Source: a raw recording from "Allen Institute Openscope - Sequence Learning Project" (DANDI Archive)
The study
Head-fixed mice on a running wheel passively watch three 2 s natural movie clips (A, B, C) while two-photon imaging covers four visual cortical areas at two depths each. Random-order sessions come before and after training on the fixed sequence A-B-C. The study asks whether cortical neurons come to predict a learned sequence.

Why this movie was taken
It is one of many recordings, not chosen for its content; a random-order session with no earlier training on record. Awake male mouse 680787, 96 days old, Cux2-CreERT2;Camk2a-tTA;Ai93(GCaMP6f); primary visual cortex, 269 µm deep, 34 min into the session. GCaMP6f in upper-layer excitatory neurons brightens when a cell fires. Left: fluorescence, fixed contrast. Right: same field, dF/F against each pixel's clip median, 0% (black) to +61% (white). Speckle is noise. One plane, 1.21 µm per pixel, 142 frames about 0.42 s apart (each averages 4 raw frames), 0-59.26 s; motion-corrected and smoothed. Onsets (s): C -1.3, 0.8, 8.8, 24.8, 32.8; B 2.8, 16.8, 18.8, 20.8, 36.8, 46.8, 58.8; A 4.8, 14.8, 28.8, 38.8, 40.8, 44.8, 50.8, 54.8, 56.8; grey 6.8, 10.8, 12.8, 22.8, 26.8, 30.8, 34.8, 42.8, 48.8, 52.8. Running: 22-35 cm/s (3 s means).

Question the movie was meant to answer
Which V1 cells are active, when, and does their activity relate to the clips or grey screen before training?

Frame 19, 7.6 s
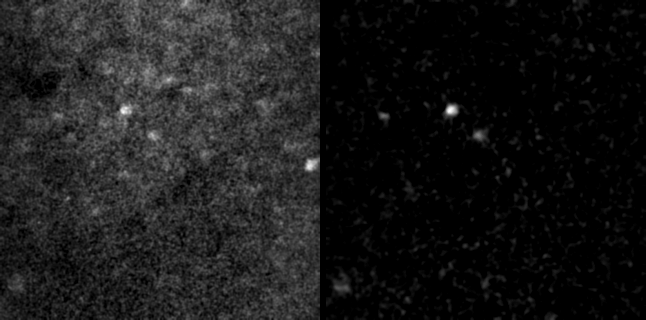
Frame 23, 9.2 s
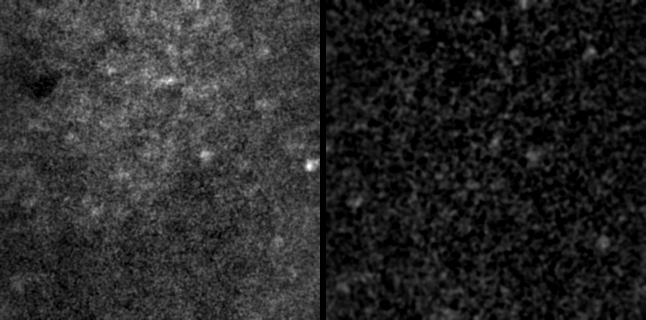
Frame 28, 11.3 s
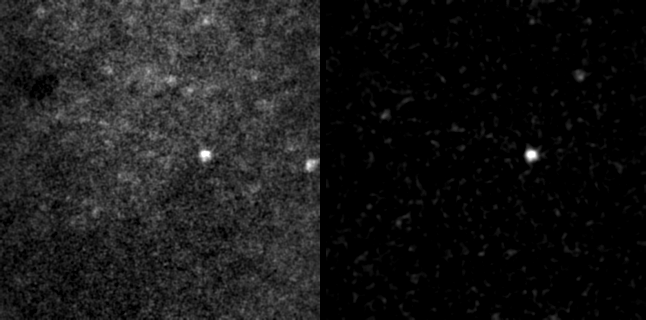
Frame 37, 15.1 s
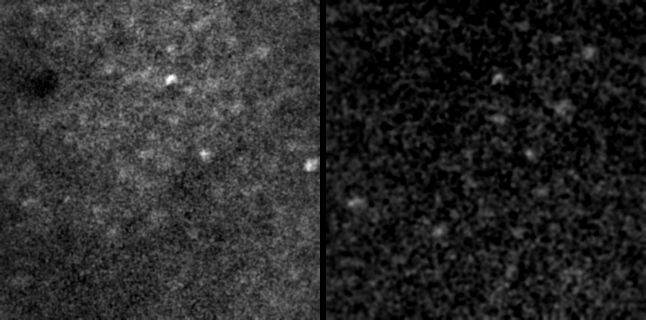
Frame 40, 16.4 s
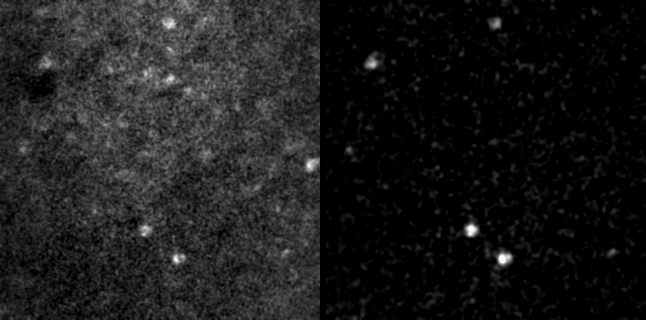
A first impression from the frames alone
The same four neurons fire in nearly the same order in two A clips 36 s apart, and only in part in the other As. Left-central and lower-central cells are lit 0.2-0.4 s into A at 5.0 s and again at 41.2 s. The cell beside the left-central one follows (strong at 6.7 and 42.0 s). A central cell then fires around the A-to-grey switch (6.7-7.6 and 43.3 s). All four positions match between the two runs. In other As the lower-central cell often fires alone, and the left-central or adjacent site is only faint (39.9, 45.0-45.4, 55.5 s). The notes treat these cells one by one. As a set they look like a stimulus-triggered chain whose later members join together on some trials, which suggests variable recurrent gain or a variable ensemble state (inference). This matters for a sequence-learning study because short ordered motifs would exist before training. Two strong runs out of nine, picked by eye, could still be chance.

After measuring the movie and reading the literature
Four neurons repeat an order within chance range
Four mouse visual-cortex cells fire in a similar order in two of nine showings of the same clip, but a two-showing match this large is expected by chance when it is picked from about 80 cells, and in the other seven showings the four do not clearly act as a set.

The question is whether four V1 neurons form a chain that clip A sets off on some presentations, or only happened to be active together twice.

The activity is real. In 2 of 9 As (4.8 and 40.8 s) all four light up at the same positions, at 12-22 times the noise, with at most 0.2 px of motion and no consecutive repeated frames. The two neighbours have separable footprints. The left-central and lower cells peak first, in the same 0.42 s frame, so their order is unresolved; the adjacent cell follows at 0.7-0.8 s and the central cell at 1.9-2.1 s.

The order is less tidy than reported. The left-central cell is already active 0.6 s before A in the first run, so A did not start it there. The adjacent cell fires strongly in the last A with both early cells silent. The lower cell fires in three As without the central one, and the central cell fires in two C clips without the others. A chain with early members recruiting later ones does not predict this (inference).

Does the set vary together? Tested on all nine trials the four covary (r=0.60, p=0.0002), but they were chosen for coinciding. In the seven other trials the correlation is 0.15 (p=0.17). Only the left-central and lower cells stay correlated (r=0.83), which leaves room for a shared state. When every cell's trials are shuffled independently, some trial pair shares four or more cells in 99.9% of shuffles; the observed six has p=0.18, and the pair 50.8/54.8 s equals it. The quartet ranks 41st of 8,855, and 83% of shuffles hold one as good. Another quartet passes (p=0.013), but not without the left-central cell (p=0.19).

I cannot say that each cell has its own A latency. Shift tests give p=0.042 for the adjacent, 0.07 for the lower, 0.077 for the left-central and 0.32 for the central cell. A shared state remains the main rival: all four are silent at 14.8 and 28.8 s, and the mean correlation over repeat cells is borderline (p=0.055). Against it, another A cell responds at 28.8 s and running does not separate the trials. Pupil and gaze are unavailable, and nine trials give little power.

Six days later the same field shows three of the cells without events and the fourth at most faint; stillness, training and plane differ, so this decides nothing. In other movies an excess for a clip appears once, in LM, uncorrected.

No paper from this dataset was found. Timed V1 episodes of variable strength under repeated movies are published (PMC8397750), as is shared gain (PMC4534383). The repeat is seen; a chain is not shown.

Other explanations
1. Shared gain, arousal or gaze state acting on separately driven cells, about 0.27. For: all four silent at 14.8 and 28.8 s; borderline mean correlation p=0.055; LC-LOW held-out r=0.83. Against: participation variance over A trials not above shuffle (p=0.26); another A cell at (24,150) has an event in 8 of 9 As, including 28.8 s; 3 s running means do not separate strong from silent trials (31.4 cm/s at 4.8, 28.8, 38.8 and 40.8 s). Pupil and gaze unavailable, so untested.

2. Recurrent chain in which early cells recruit later ones, about 0.05. For: similar order in 2 of 9 As. Against: ADJ fires without LC/LOW, LOW without CEN, CEN alone in C, LC about 0.6 s before A in one of the two runs; no set-wise covariance held out. Not excluded; no test here is causal.

3. Artefact, about 0.03. Motion, consecutive repeated frames and crosstalk checked and rejected. Averaging 4 raw frames (0.42 s) merges LC and LOW into one frame and sets latency precision, but cannot create separate bright somata at fixed places. The dF/F median changes display only; traces were taken from the fluorescence panel. Excerpting one minute matters most: it leaves nine A trials, which is what lets a picked pair look special.

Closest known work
Nearest: PMC8397750 (Xia 2021; passages opened). Mouse V1 excitatory cells answer repeated movie clips with sparse, precisely timed episodes whose strength varies over trials and weeks; tensor components show co-active cells and trial gains. Same: timed episodes, variable strength. Differs: 30 s clip, 30 trials a session, GCaMP6s, no test for a chain of named cells within one trial. What is left as new: only the untested idea that successive episodes of one 2 s clip come and go together.

PMC4534383 (Lin 2015; passages opened): shared multiplicative gain and additive offset in visual cortex, including awake mouse with gratings. Matches rival 1; differs in stimulus and method.

PMC10849505 (Knudstrup; passages opened): L2/3 V1 cells with consistent times (time fields) before and after training; 250 ms sequence elements, not natural clips.

PMC5955581 (Dechery and MacLean; passages opened): single-trial covariation and functional triplet motifs under gratings; not ordered chains in movies.

PMC10774145 (recurrent circuits in V1; abstract only): relevant to the chain rival, not opened.

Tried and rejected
Shuffling only the four chosen cells gives p=0.0002-0.0003, invalid because of selection; replaced by whole-population shuffles and held-out trials. A check dropped the last A by its window rule; repeated with all nine in a check, same conclusion. My earlier reading that each of the four has its own A latency was narrowed: shift tests do not support it for CEN and only weakly for LC and LOW. LC-ADJ crosstalk tested and rejected. Running as the switch not supported at 3 s resolution. Automatic detection missed LC (nearest ROI 10 px), so it was added by hand for checks and is absent from a check. Positive control: the pipeline finds 3 cells with same-phase A events in 4 or more trials against 0.1 under circular shifts.

